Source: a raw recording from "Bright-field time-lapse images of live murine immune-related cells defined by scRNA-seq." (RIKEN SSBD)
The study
The depositors filmed single live mouse cells, then isolated each with an automated cell picker and assigned its type by single-cell RNA sequencing. One set covers three cell lines (T cell, leukemia, hematopoietic progenitor); the other covers primary peripheral blood mononuclear cells (CD4+ T, CD8+ T and B cells).

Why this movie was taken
It is one of many recordings pairing a cell's appearance over time with its sequenced type; it was not chosen for a particular event. It shows one primary CD8+ T cell. No treatment, stimulus or control is recorded; medium, temperature and substrate are unknown. Imaging is label-free bright field (Nikon Ti2-E, 20x), one focal plane; grey levels are optical contrast and depend on focus, not a reporter. There are 30 frames, 1 min apart, 0 to 29 min. The single panel is a 32 x 32 µm crop, enlarged 4x from 100 x 100 pixels (0.08 µm per pixel as shown; original sampling 0.32 µm), with fixed contrast and no averaging. The crop appears re-centred on the cell each frame (inferred), so travel cannot be measured. Any other cell in view is of unknown type.

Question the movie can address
What do the outline, surface and internal contrast of this cell do over 29 minutes, if anything?

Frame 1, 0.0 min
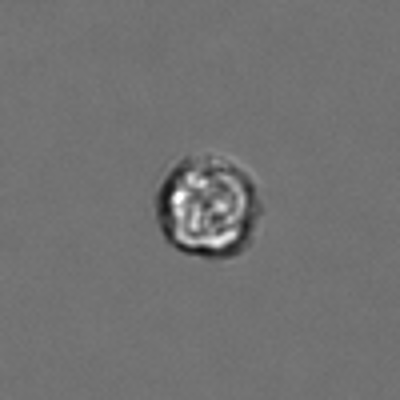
This is a single CD8+ T cell from mouse blood, a lymphocyte that in the body circulates and scans other cells' MHC class I with its T-cell receptor, killing only after activation. Resting cells of this type are known to be small, with a nucleus of mostly condensed chromatin filling most of the volume, a thin rim of cytoplasm holding a few mitochondria, and a cortex of actin and myosin under a membrane bearing short microvilli. That cortex keeps the cell round in suspension. When chemokine, adhesion or receptor signals arrive, it can be remodelled within minutes into a leading edge and a uropod. No stimulus is recorded here, so the movie asks what an isolated cell's surface and interior do by themselves.

At the start the cell is rounded and unpolarised, about 8 µm across, with no lamellipodium or uropod and no neighbour touching it. Its edge is not perfectly smooth: a faint, small bump sits on one flank and the rim is less distinct at one end, possibly low ruffles or membrane slightly out of focus. The coarse internal texture probably combines chromatin clumps, the nuclear boundary and organelles, which bright field cannot separate. The continuous outline suggests an intact cell, but one frame cannot establish viability or activation.

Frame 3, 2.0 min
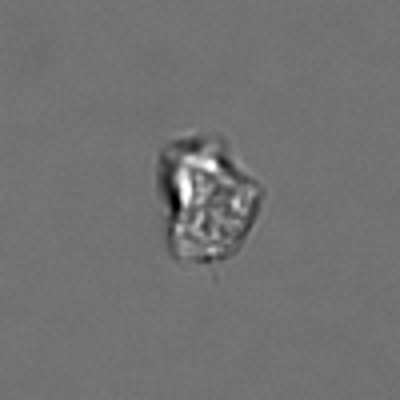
The CD8+ T cell has broken its round symmetry and begun to move, so its cortex is being actively remodelled. Within the first minute it stretches from about 8 µm across to a pear roughly 10 µm long and shifts about 3 µm, with the narrow, granule-bearing end trailing. A minute later, after a further 3 µm the same way, the leading end is a thicker, blurred knob, while the trailing end is broad, with a fainter rim, as if flattened against the substrate. One flank is drawn into a corner, and a hair-like process about 1 µm long projects behind the broad end.

In motile T cells, Rac and Arp2/3-driven actin pushes the front outward while RhoA and myosin II squeeze the rear. By its displacement against the fixed background, the knob is the candidate front, thick or lifted, and the broad end the candidate rear, although passive drift or rotation could contribute. The hair's place at the trailing end favours a retraction fibre over a filopodium. The angular outline argues against simple apoptotic blebbing; the trigger remains unknown.

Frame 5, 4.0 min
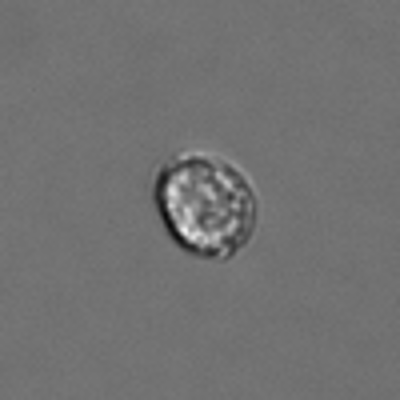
The CD8+ T cell polarises more clearly but stalls, then loses that shape within a minute, so its polarity is not yet stable. At 3 min it is a pear about 12-13 µm long that has hardly left its place. The blurred knob, which led earlier, has narrowed to a neck-and-bulb, while a low-contrast lobe spreads beyond an oval internal contour at the other end. That contour is probably the nuclear boundary and the lobe nucleus-free cytoplasm. With no displacement, neither end can be called the front here; the knob may be a lifted protrusion that found no grip. The hair-like process is gone.

By 4 min the cell is a compact oval of about 8 by 9 µm, with a thin crescent of cytoplasm along one flank and a small notch at its end. Its centre has moved about 2 µm away from the knob, because the knob was drawn in while the opposite edge held its ground. Cortical tension probably did this, the spare membrane probably folding into microvilli. The cell tipping upright, so that the knob is viewed end-on, would look similar. The intact outline and retained internal texture give no sign of lysis.

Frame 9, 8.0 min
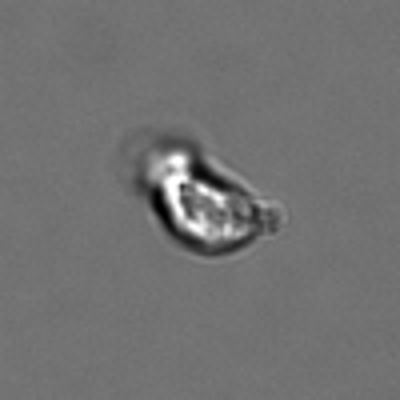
The CD8+ T cell keeps making and withdrawing protrusions almost on the spot, then polarises strongly and sets off, so the rounding at 4 min was a pause. At 5 min one end tapers into two corners with a thin veil between them. By 6 min a smooth lobe about 2 µm wide sits there, and a minute later a granular crescent occupies the opposite end of an oval body; none of these steps carries the cell more than about 2.5 µm. At 8 min the cell is about 13 µm long, with a blurred, thick knob at one end and a small, sharply focused, granular lobe at the other, and it has moved 5-6 µm with the knob end ahead.

The knob is therefore probably a leading protrusion lifted off the substrate, and the granular lobe a trailing, uropod-like end near it. Actin growth ahead and myosin squeezing behind would explain this, although a pressure-driven bleb could also form the knob or the smooth lobe. Because the lobes change ends, the polarity axis either re-forms or the cell turns; one-minute sampling cannot separate these. The stronger rim contrast at 8 min probably reflects thickness or focus. Withdrawal of the lobes argues against progressive apoptotic fragmentation.

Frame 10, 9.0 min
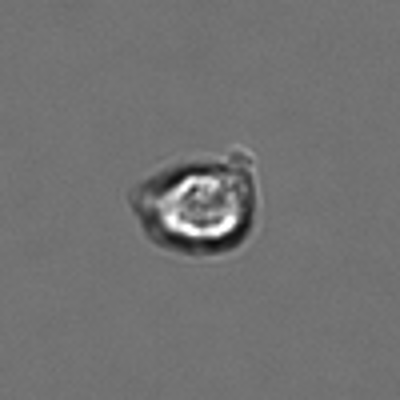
The CD8+ T cell pulls its long shape in for a second time, repeating the 3-to-4 min collapse but less completely. Within a minute it shortens from about 13 to 10 µm and widens into an oval about 8 µm across. The thick, lifted knob has shrunk to a short, blurred point, while a small, sharply focused lobe of about 2 µm is now on the shoulder of the body.

The lobe sits within about 1 µm of where it was a minute earlier, while the centre of the cell has swung about 6 µm past it, partly because the knob was drawn back. It is therefore probably the same lobe, held at or near the substrate while the body pivoted around it. Myosin II tension in the cortex probably drew the knob's cytoplasm back into the body; tipping of the knob over the cell would look similar. Granular texture lies just beneath the lobe, where the inner bright contour is interrupted, so nucleus-free cytoplasm with organelles probably sits at its base. Unlike at 4 min, both ends stay marked, so some polarity may survive this contraction. The outline remains continuous.

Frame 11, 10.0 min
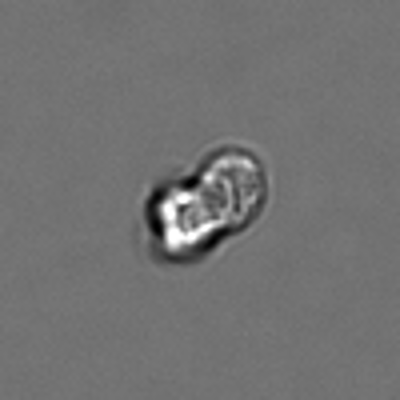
The CD8+ T cell re-polarises within a minute and advances with its thick, high-contrast end, leaving a rounded dome behind where the small lobe sat at 9 min. It goes from an oval to an hourglass about 12 µm long, with little obvious change in projected area, so it is probably redistributing its contents rather than growing. The cell moves about 3 µm toward the thick end, which extends past its previous outline. The dome, smooth and about 6 µm wide with a softer rim, lies mostly on ground the cell already covered, so it is body that has yet to follow rather than a new front.

This supports the idea that some polarity survived the last contraction, with the lobe's side as the rear. Actin growth or a pressure-driven protrusion probably extends the leading end, and cortical tension probably pinches the waist. A curved boundary crosses the dome, with granular material beyond it: probably the rear nuclear edge with organelle-bearing cytoplasm behind it. It could instead be a step in cell thickness. The waist alone is not evidence of division, since no mitotic stage is recognisable.

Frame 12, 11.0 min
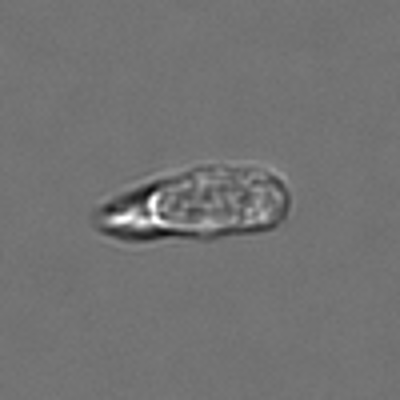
The CD8+ T cell carries the polarisation begun at 10 min into its longest shape so far and moves about 8 µm within the minute, narrow end first. It is now a hand-mirror about 16 µm long and 6 µm wide. The dome and waist have merged into one smooth-sided, blunt-ended body that trails, while the thick leading end has narrowed into a strongly contrasted extension about 4-5 µm long. Dome and thick end keep their relative places, although the axis has turned, so polarity probably persisted across this minute.

The narrow extension looks like a tail, yet it lies beyond all the ground covered before, so it is probably a thick or lifted leading protrusion. Actin probably extended it while myosin II behind squeezed the contents forward through the former waist. The body's low-contrast rim suggests it is thinner or better focused. A sharp arc at the base of the extension may be the forward nuclear edge, with granular cytoplasm at the trailing end, though a step in thickness could look similar. Loss of the waist further weakens any reading of division.

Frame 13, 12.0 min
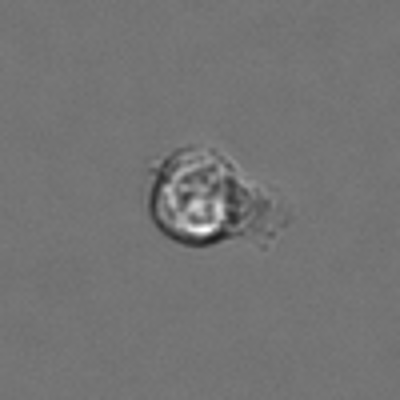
The CD8+ T cell collapses from its longest shape within a minute and stops travelling, its third strong shortening, but this time it leaves a very thin sheet on one side. The narrow leading extension and the blunt rear have both drawn about 4 µm into a body of about 7 by 8 µm, whose centre has hardly moved. A faint, ragged fan reaches some 4 µm beyond the body, and its outer margin lies where the blunt rear edge stood a minute earlier.

That match makes the fan more probably membrane left attached as the rear pulled away than a new lamellipodium, with the tiny spots at its margin as ends of retraction fibres or small adhesions. It is thin enough to exclude the nucleus, which probably lies within the oval contour in the body. Myosin II tension probably drew both ends in; the smaller projected area suggests that the body became taller, although a tilted extension would also be hidden. A short spike marks the side opposite the fan. The body's retained contrast argues against lysis.

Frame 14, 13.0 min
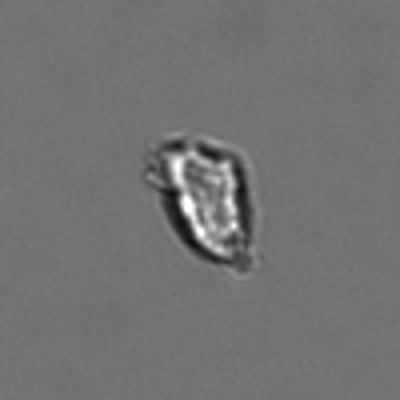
The CD8+ T cell lets go of the thin sheet within a minute, elongates along a new axis and moves about 5 µm, away from the side the fan was on. The body changes from a 7 by 8 µm oval to a wedge about 12 µm long and 6 µm wide, blunt at its leading end and tapering behind to a small, low-contrast nub. The fan's loss while the cell moved off fits attached membrane that released as the rear came free.

A cluster of short, finger-like folds, about 1.5-2 µm long, now projects from the flank near the blunt leading end, roughly where the spike was at 12 min. Local actin growth probably enlarged that spike into ruffles or filopodia, though rotation could also have brought them into view. The nub is probably the fan's remnant or a small uropod. The heavier rim all round suggests a thicker, less spread cell, or a focus change. The elongated interior suggests that the nucleus deforms with the body.

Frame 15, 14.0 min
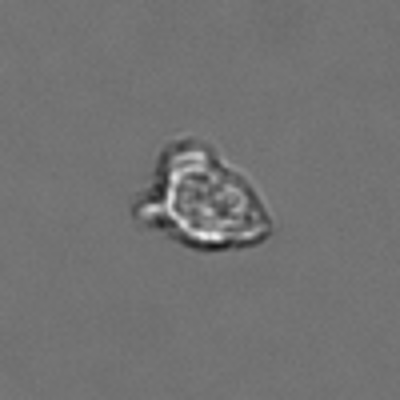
The CD8+ T cell remodels its leading side into a knob and a stout finger while its trailing end thins, and it moves another 3-4 µm toward the finger's side. The 12 µm wedge shortens to a teardrop with a body about 8-9 µm across. Its heavy rim has faded along the flank leading to a pointed corner that trails, where the edge is probably thin and close to the substrate. The former blunt end is now a blurred, stepped knob about 4 µm wide, probably a thick or lifted protrusion, which agrees with that end leading at 13 min.

The cluster of folds has given way to one stout finger, nearly 3 µm long, beside the knob. Folds may have merged and lengthened through actin growth, or the finger may be a tether or small bleb; its place on the leading side favours an exploratory protrusion. The cell's projected area does not grow, so this is redistribution, not overall spreading. More granules and a ring-like contour about 2 µm wide now show inside, because the body is thinner or in better focus; the ring could be a vesicle or nuclear detail.

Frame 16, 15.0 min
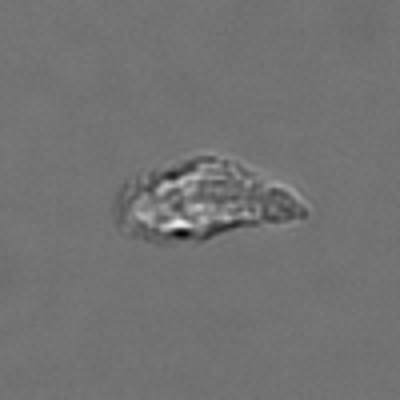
The CD8+ T cell stretches fully along the axis it began to set up at 14 min, its second extension to about 15 µm, and moves about 6 µm with the fringed end ahead. The pointed corner has become a trailing, low-contrast, granular lobe about 3-4 µm long, set off from the body by a slight narrowing. The lobe lies on ground the cell covered a minute earlier, so it did not push out as a front. It is probably a uropod drawn out behind the body, its granules suggesting organelles gathered there.

The stepped knob and stout finger are no longer separate; the leading end is now a blurred, fringed taper, probably a lifted, ruffling protrusion that absorbed them, though rolling could hide them. The heavy rim has broken up along most of the body, which suggests thinning, while one strongly refractile spot remains near the front, perhaps a steep fold or thick cortex. The ring contour is lost, so it was not a stable landmark. The leading and trailing sides persisted across this minute.

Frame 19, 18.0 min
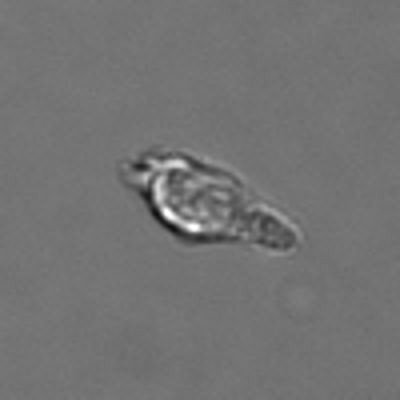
The CD8+ T cell travels about 13 µm in three minutes while keeping one polarity, longer than in earlier cycles, and rebuilds both ends as it goes. The trailing granular lobe shrinks to a narrow point by 16 min. By 17 min, when the cell has almost paused, it has merged into a smooth, blunt end of a rounded oblong. A minute later, after a 7 µm step, a lobe 4-5 µm long and 3 µm wide stands there again behind a neck. The cell is again nearly 16 µm long, its axis tilted. The leading end goes from a layered cap to a blurred veil, then to a compact, strongly contrasted tip.

The granular lobe is therefore behaving as a uropod, with the veil as a lifted, ruffling front. This fits known T-cell anatomy, in which the microtubule-organising centre and ERM proteins concentrate in the uropod (PMC3826749). The lobe empties when the cell slows and is drawn out again when it speeds up, so cytoplasm probably flows through the neck while the bulky nucleus stays in the rounded body ahead. Neither the granules nor the nucleus is identified by a label.

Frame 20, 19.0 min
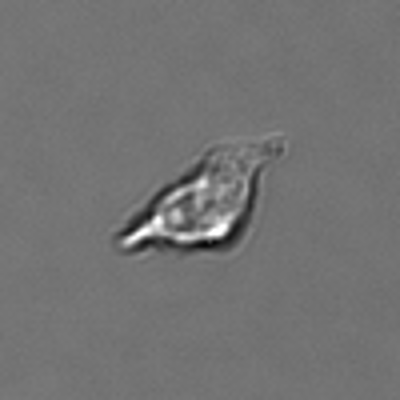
The CD8+ T cell turns sharply, changing its direction of travel by about 100° while keeping its full 16 µm length and the same rear. Its centre moves about 9 µm, yet the tip of the granular end shifts only about 3 µm, so the body has swung around a rear that stayed nearly in place, tilting the long axis by 50-55°. The neck in front of the granular lobe has opened into a broad, low-contrast shoulder full of fine granules, leaving only a nub about 2 µm wide at its tip. Cytoplasm has probably drained from the uropod into a flatter region ahead of it, pulled by the advancing body or squeezed by myosin II.

The compact opposite tip is now a straight, refractile extension about 3.5 µm long and 1-2 µm wide that points the new way. It looks like a tail, but it leads, so it is probably a thick or lifted protrusion, or a veil seen edge-on. An adhesion at the nub could explain the pivot, though none is visible.

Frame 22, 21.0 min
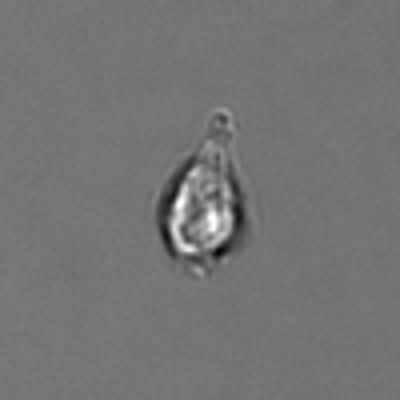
The CD8+ T cell makes its fastest run, about 15 µm in the first minute and 10 µm in the second, with the granular nub trailing and the folded end leading. By 20 min the nub is a finger about 2 µm wide, and by 21 min it tops a tapering neck filled with fine granules. The broad shoulder has drawn in, leaving a teardrop body about 7 µm wide. The leading extension becomes a blurred, folded lobe about 5 µm wide by 20 min, then shrinks within a minute to a small flap as the cell shortens from about 16 to 14 µm.

This is the classical amoeboid layout: a lasting, organelle-filled stalk behind, probably a uropod held narrow by myosin II, and fast-changing folds ahead, probably an actin-driven, ruffling front lifted off the substrate. The folds could instead be pressure-driven blebs. The axis keeps turning with the direction of travel, so the cell is re-aiming as it moves rather than pivoting on the spot. In human naive CD4+ T cells, adherent crawling averages about 14 µm/min and non-adherent swimming about 6 (PMC10562802), so this burst is within the known range for crawling, though contact is not visible here.

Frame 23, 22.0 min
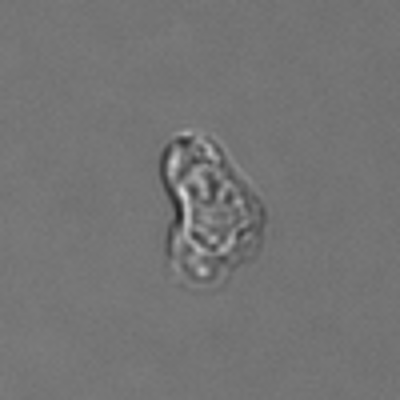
The CD8+ T cell slows to about 6 µm in this minute and flattens, spreading thin cytoplasm around its leading end, where the folds were. It goes from a narrow teardrop to a bent, kidney-like shape about 13 µm long and 8 µm wide. A low-contrast margin, 2-3 µm deep at its widest, now extends beyond a U-shaped internal contour at this end and up one flank, onto ground not covered a minute before. Actin growth probably drives the margin as a lamellipodium, and the contour is probably the forward nuclear edge, clearer because the cell is thinner; part of the lost contrast may be focus.

The trailing granular stalk has been drawn into a blunt end about 4 µm wide, still holding granules and a thick rim on one side. This is probably the uropod shortening into the body as the cell slows, so the rear keeps its place and content but not its stalk shape. The heavy rim along the concave flank is probably a steeper, contracted side. Rolling could produce some of these changes.

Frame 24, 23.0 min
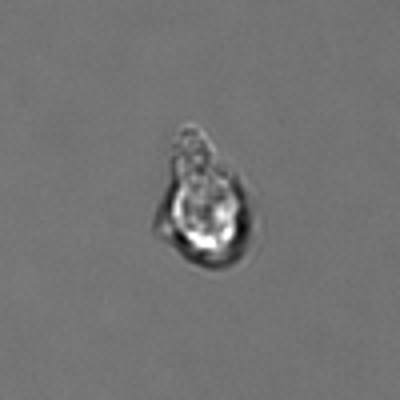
The CD8+ T cell keeps moving, about 5 µm in the same direction, but replaces its thin leading margin with a compact, rounded front, while its trailing granular end narrows again into a stalk. The bent, flattened shape becomes a pear about 12 µm long with a body roughly 7 µm wide. The margin gives way to a thick, strongly refractile rim, so the leading end is probably now taller or lifted, as myosin II tension rounds the cortex. Part of the contrast could be focus, but the stalk stays sharp and faint beside it, which suggests a real difference in height within the cell.

The stalk, about 3-4 µm long and 3 µm wide, re-forms where the blunt granular end lay and trails, as a uropod should; its shape cycles while its place at the rear does not. Losing the lamellipodium-like margin did not stop the cell, so it is not the only way this cell advances; flow of cytoplasm into a rounded, pressure-driven front is another possibility. A small triangular flap on one flank may be the margin's remnant or a new ruffle.

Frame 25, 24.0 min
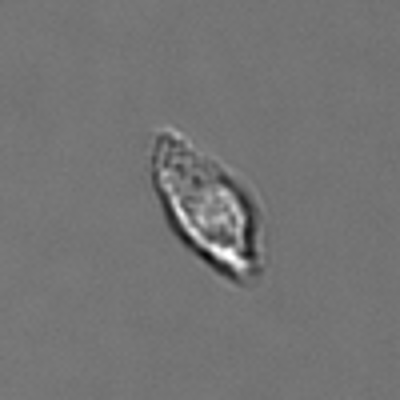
The CD8+ T cell stretches out again within a minute and turns by about 35° as it moves nearly 5 µm, its trailing stalk and rounded body merging into one spindle about 14-15 µm long and 6-7 µm wide. The neck has opened, so fine granules now lie in a broad, low-contrast rear continuous with the body. Cytoplasm has probably flowed between the two compartments as tension at the neck relaxed. The small flank flap is gone, either withdrawn or smoothed into the straighter cortex.

The leading end changes from a round, refractile cap to a narrow, truncated tip, still strongly contrasted and probably thick or lifted. It has advanced past the previous outline, so despite its tail-like form it is a leading protrusion, as at 19 min, though a fold seen edge-on could look similar. The stalk's loss shows that the uropod's shape is not fixed, while the granules remain at the rear. The oval interior has lengthened along the cell axis, which suggests that the nucleus deforms with the body.

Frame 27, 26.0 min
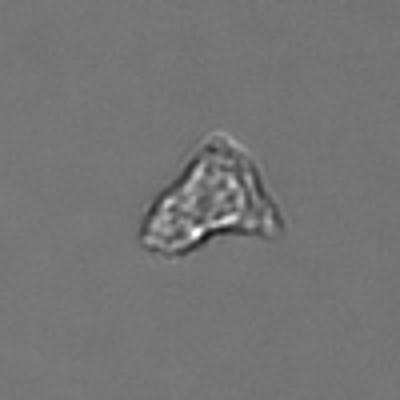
The CD8+ T cell stops and loses its long axis, then protrudes in several directions and creeps off toward one of them. By 25 min the spindle has become an oval of about 8 by 9 µm that has moved less than 1 µm, a contraction that closely resembles the one at 4 min, again with a thin crescent beside a rounded internal contour. The contour is probably the nuclear edge and the crescent nucleus-free cytoplasm. Cortical myosin II tension would explain this, though the cell tipping upright would look similar.

A minute later the cell is a triangle about 11 µm across, with a broad granular lobe, a low-contrast peak and a thin, folded corner. Its centre shifts about 3 µm toward the broad lobe, which covers new ground, while the peak stays within the old outline. The lobe is thus the strongest of the competing protrusions, and the folded corner, lying on the crescent's flank, probably grew from that cytoplasm. The concave edge between lobe and corner may be under tension, perhaps between adhesions. The neck and granular stalk are gone, so the uropod seen earlier has been dismantled, at least for now.

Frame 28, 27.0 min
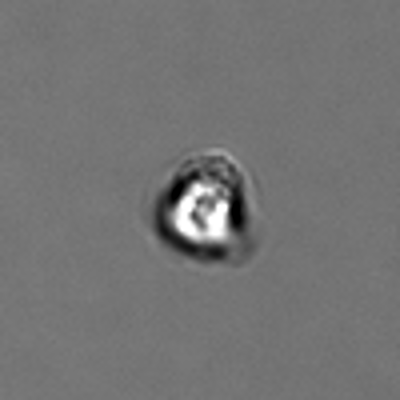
The CD8+ T cell withdraws most of its competing protrusions within a minute and gathers into its most strongly refractile shape so far, probably rearing up off the substrate. The 11 µm triangle becomes a compact body about 7 by 9 µm. Its broad granular lobe and concave edge are gone, and the folded corner is reduced to a blurred stub. Cortical myosin II tension probably pulled these in once any adhesions holding the corners let go. The cell moves only about 3 µm meanwhile, away from the low-contrast peak.

That peak survives as a finely textured cap about 2 µm deep at the trailing side, probably the region nearest the substrate and perhaps a re-forming rear. Its sharpness beside the blurred, lens-like body argues against a whole-field focus shift and suggests that the cell is tilted, with most of its volume higher up. The bright centre is then mainly light bent by a thick body, not a nuclear change. Apoptotic shrinkage could also raise refractility, but the cell has recovered from earlier contractions; re-spreading would argue against it.

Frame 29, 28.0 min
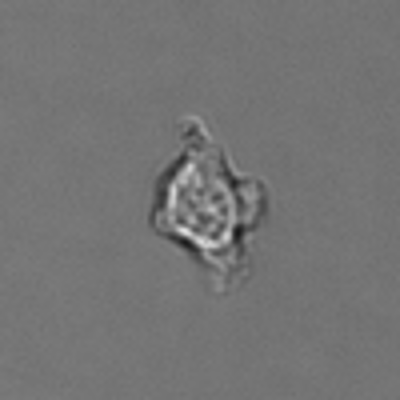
The CD8+ T cell settles back down and re-spreads within a minute, and moves about 5 µm even though it sends out protrusions on several sides at once. The compact, lens-like body becomes an irregular shape about 14 µm long, tips included, and its glare gives way to mottled texture inside a clear contour, probably the nuclear edge. This fits the rearing-up reading at 27 min: a lower, thinner cell bends light less, although a focus shift may contribute.

The textured cap has narrowed into a trailing peak ending in a thin hook, probably a small uropod being drawn out. A ragged fringe about 3 µm long extends at the opposite, leading end, near the former stub, probably as actin-rich folds. A rounded lobe about 3 by 4 µm on one flank could be a filled protrusion or a pressure-driven bleb. Re-spreading and renewed movement argue against apoptotic shrinkage; apoptotic cells can also bleb, but the thin, angular extensions favour live remodelling.

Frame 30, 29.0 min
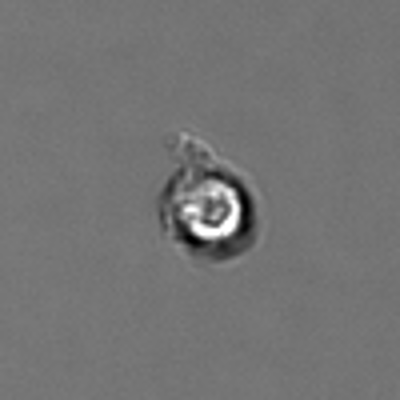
The CD8+ T cell pulls in most of its protrusions and rounds up again within a minute, repeating the 27 min contraction with strong, though slightly weaker, refractility. It still moves nearly 5 µm. The 14 µm irregular shape becomes a nearly circular body about 8 µm across. The flank lobe and ragged fringe are gone, leaving a smooth, blurred crescent at the leading side, perhaps a lifted fold or remnant. Cortical myosin II tension probably gathered the cytoplasm into a taller body that bends light like a lens, so the bright ring need not be nuclear.

The peak persists as a thin, textured flap 2-3 µm long, sharp beside the glaring body. It has been carried several micrometres along behind the cell, so it is probably a trailing, near-substrate remnant of the rear rather than a fixed anchor; neither adhesion nor actin is visible.

The movie ends before any re-spreading, so the outcome of this rounding is unknown. Earlier recoveries favour another reversible contraction over apoptosis. Over 29 minutes the cell migrated with repeated stops and turns: its path sums to about 130 µm, for a net displacement of about 65 µm, and no division is visible.

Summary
This CD8+ T cell migrates with repeated stops and turns while it breaks and restores its symmetry. Measured against the fixed background, its path sums to about 130 µm in 29 min (mean 4.5 µm/min), for a net displacement of about 65 µm. Actin growth probably extends the front, while myosin II tension squeezes the rear and pulls protrusions back; neither protein is labelled. The cell starts round, about 8 µm across (0 min), moves about 3 µm/min until 2 min, then stalls and changes shape nearly on the spot until 7 min. It stretches at 8, shortens at 9 and reaches about 16 µm at 11 during an 8 µm step. At 12 min it collapses and stops, leaving a thin fan where its rear had been. From 15 to 24 min it is mostly elongated and polarised, with a sharp turn at 19 and its fastest run at 20-21 min (about 15 and 10 µm/min). It rounds and pauses at 25, then alternates spreading (26, 28) with tall, refractile shapes (27, 29) while still moving. The nucleus probably deforms with the body. The last rounding has no seen outcome.

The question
The movie answers the descriptive question clearly. The outline alternates between compact (0, 4, 25, 27, 29 min) and elongated or angular (11, 15, 18-19, 24 min), often within a minute. The surface makes and withdraws lobes, folds, a fan (12 min) and a granular stalk (21, 23 min). Internal contrast is mottled when the cell is thin and strongly lens-like at 8-10, 27 and 29 min, in both long and compact shapes, which probably reflects height, tilt and focus more than chemistry. Shape and motion are linked: from 15 to 24 min a sharp, granular end trails and a blurred, folded or refractile end leads, so front and rear can be assigned. Several narrow, tail-like tips (11, 19, 24 min) are leading. Why the cell contracts is only partly answered, since contraction, rolling and tipping look alike at this sampling. Slow passive drift cannot be fully excluded, but displacement often follows the cell's own axis, and two rounded cells from the same plate made steps of about 1 µm on average. It cannot show activation or stimulus. No division is visible, and repeated recovery argues against progressive apoptosis until 28 min.

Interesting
1. Some contractions coincide with pauses (4, 12 and 25 min), and the fastest run with a long-lived rear stalk. Cortical tension may build and release in pulses that reset polarity. The shape changes and pauses are measured, their cause is not. Imaging every few seconds in 3D with an F-actin reporter, with and without ROCK or myosin II inhibition, would test this.

2. The granular end trails from 15 to 24 min while the cell turns through more than 90°, and at 19 min the body swings around it. It is probably an organelle-bearing uropod; in T cells with disrupted microtubules, loss of a stable uropod goes with frequent turning (PMC2808253). Oddly, here the front is the blurred, probably lifted end. The cell may be poorly attached: naive human T cells can swim as well as crawl (PMC10562802). Microtubule, CD44 or phospho-ERM labels with interference reflection imaging would test this.

3. The cell is very motile although no stimulus is recorded, while the two rounded same-plate cells, both CD4+, stayed almost in place. It could be an effector or memory cell, or one responding to serum, substrate or handling. Confidence is low from one cell. Comparing tracks with each cell's transcriptome, and filming sorted naive and memory cells on passivated and ICAM-1 surfaces, would test this.

